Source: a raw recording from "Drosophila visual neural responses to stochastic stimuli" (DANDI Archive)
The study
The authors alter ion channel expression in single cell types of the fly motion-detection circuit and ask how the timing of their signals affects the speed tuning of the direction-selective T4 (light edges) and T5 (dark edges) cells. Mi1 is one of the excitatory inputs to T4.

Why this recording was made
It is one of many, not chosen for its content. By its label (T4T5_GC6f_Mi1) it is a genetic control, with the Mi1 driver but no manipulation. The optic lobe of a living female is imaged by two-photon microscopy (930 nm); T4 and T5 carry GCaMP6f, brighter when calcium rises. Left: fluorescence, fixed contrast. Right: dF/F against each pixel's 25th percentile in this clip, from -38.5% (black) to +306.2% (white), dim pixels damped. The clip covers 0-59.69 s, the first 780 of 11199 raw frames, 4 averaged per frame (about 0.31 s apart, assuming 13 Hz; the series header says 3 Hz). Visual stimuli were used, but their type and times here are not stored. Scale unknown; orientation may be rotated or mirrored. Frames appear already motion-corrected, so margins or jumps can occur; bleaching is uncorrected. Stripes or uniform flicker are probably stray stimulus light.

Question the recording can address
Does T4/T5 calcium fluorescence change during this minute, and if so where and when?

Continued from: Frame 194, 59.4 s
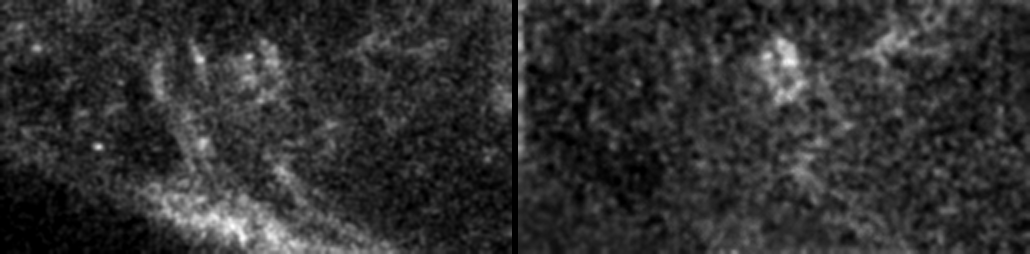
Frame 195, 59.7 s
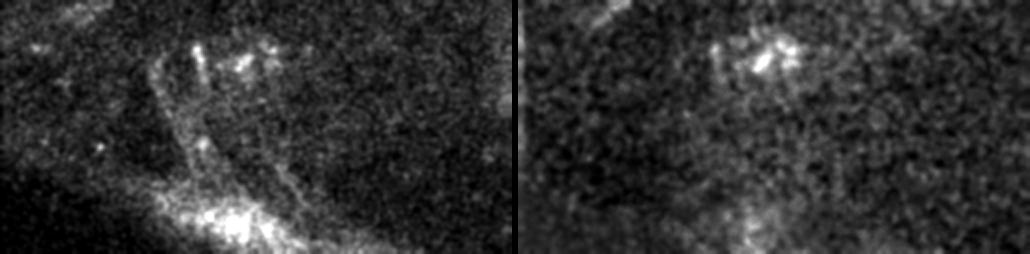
Calcium activity in the interior T4/T5 processes is being redistributed, not simply decaying. The half of the ring-like cluster nearer the margin falls to baseline, while its far side breaks into a few spots and a short, rod-like process beside it, toward the main neurites, becomes the strongest dF/F signal, equally clear in raw fluorescence. The distant branched patch is back to baseline and the glow around the hook fades within the same 0.3 s. Some cells or compartments are probably being driven as others decay.

The marginal band near the neurite base jumps from about 45% to twice its baseline in this frame. The stretch and the interior cluster that lit up together at 11.7 s are thus active together again, so the wave is repeating the first one. Margin and interior seem to respond according to their place along the direction of travel, which would also explain why the order looked reversed at 33 s.

Tissue movement may contribute: the main neurite straightens, the short neurite sharpens with weak dF/F, and a new patch appears at the field's edge. The clip ends before any decay could show how long these signals last.

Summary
T4 and T5 cells compute the direction of moving light and dark edges by comparing differently timed inputs from neighbouring points; Mi1 is one of T4's excitatory inputs. In this control, GCaMP6f reports calcium in their processes, mixed with changes in focal depth.

The population was mostly quiet, with five waves of activity about 12 s apart. The first crossed interior and margin together from 10.8 s and ended at the margin's dim end at 12.6 s. A weaker wave followed the same route from 22.8 s. A strong one ran the opposite way from 32.9 to 34.8 s, and a weaker one, mostly interior, followed its direction at 46-47 s. The last began at 58.8 s where the first and second had begun and was unfinished when the clip ended. Slower signals at the dim end (25-42 s) and in a hooked neurite (45-56 s) outlasted the waves and may partly be tissue displacement.

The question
Yes. T4/T5 fluorescence changes locally, transiently and in order. One interior site peaks at 10.8, 22.8 and 58.8 s, and response times in the first and third waves are mirror images across the field (rank correlation -0.79), while the tissue stays in register to about one pixel. Focus shifts alone would not produce this. A visual stimulus is very probably the cause: activity in four other flies of the series is grouped at similar times (mean pairwise correlation 0.55, above chance). Faint light outside the tissue rises near 11, 33 and 59 s and falls near 22-26 and 45-48 s in all five. Light edges followed by dark edges, with direction reversed in the second pair, would explain both. The stimulus itself is not recorded, and this clip cannot separate T4 from T5 cells or test Mi1's role.

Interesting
1. Waves that coincide with brightening were stronger than those that coincide with darkening, most clearly in the margin (peaks near the neurites of about 450 and 400 units against 150 and 150). T4 terminals, which respond to light edges (PMC5582866), may dominate here, or the dark edges may have been weaker stimuli for T5. Confidence in the difference is moderate, in its cause low. Labelling T4 and T5 separately during logged edges would test this.

2. Much of the margin, and some interior sites, responded to both directions. Each T4/T5 cell prefers one direction and its axon ends in one of four lobula plate layers (PMC7069908), so this probably reflects intermingled cells of different subtypes, or dendrites imaged outside the layers. Confidence is moderate. Subtype-specific labelling, or a stack that locates the layers, would decide.

3. Signals lost half their height in 0.3-0.6 s in the interior but in about 0.9 s in the margin, where raised levels then lasted for seconds. Many overlapping responses, slower calcium clearance or displaced tissue could explain this. Confidence that the difference is biological is moderate for the fast decay and low for the plateaus. Brief flashes with a calcium-insensitive red marker would test it.

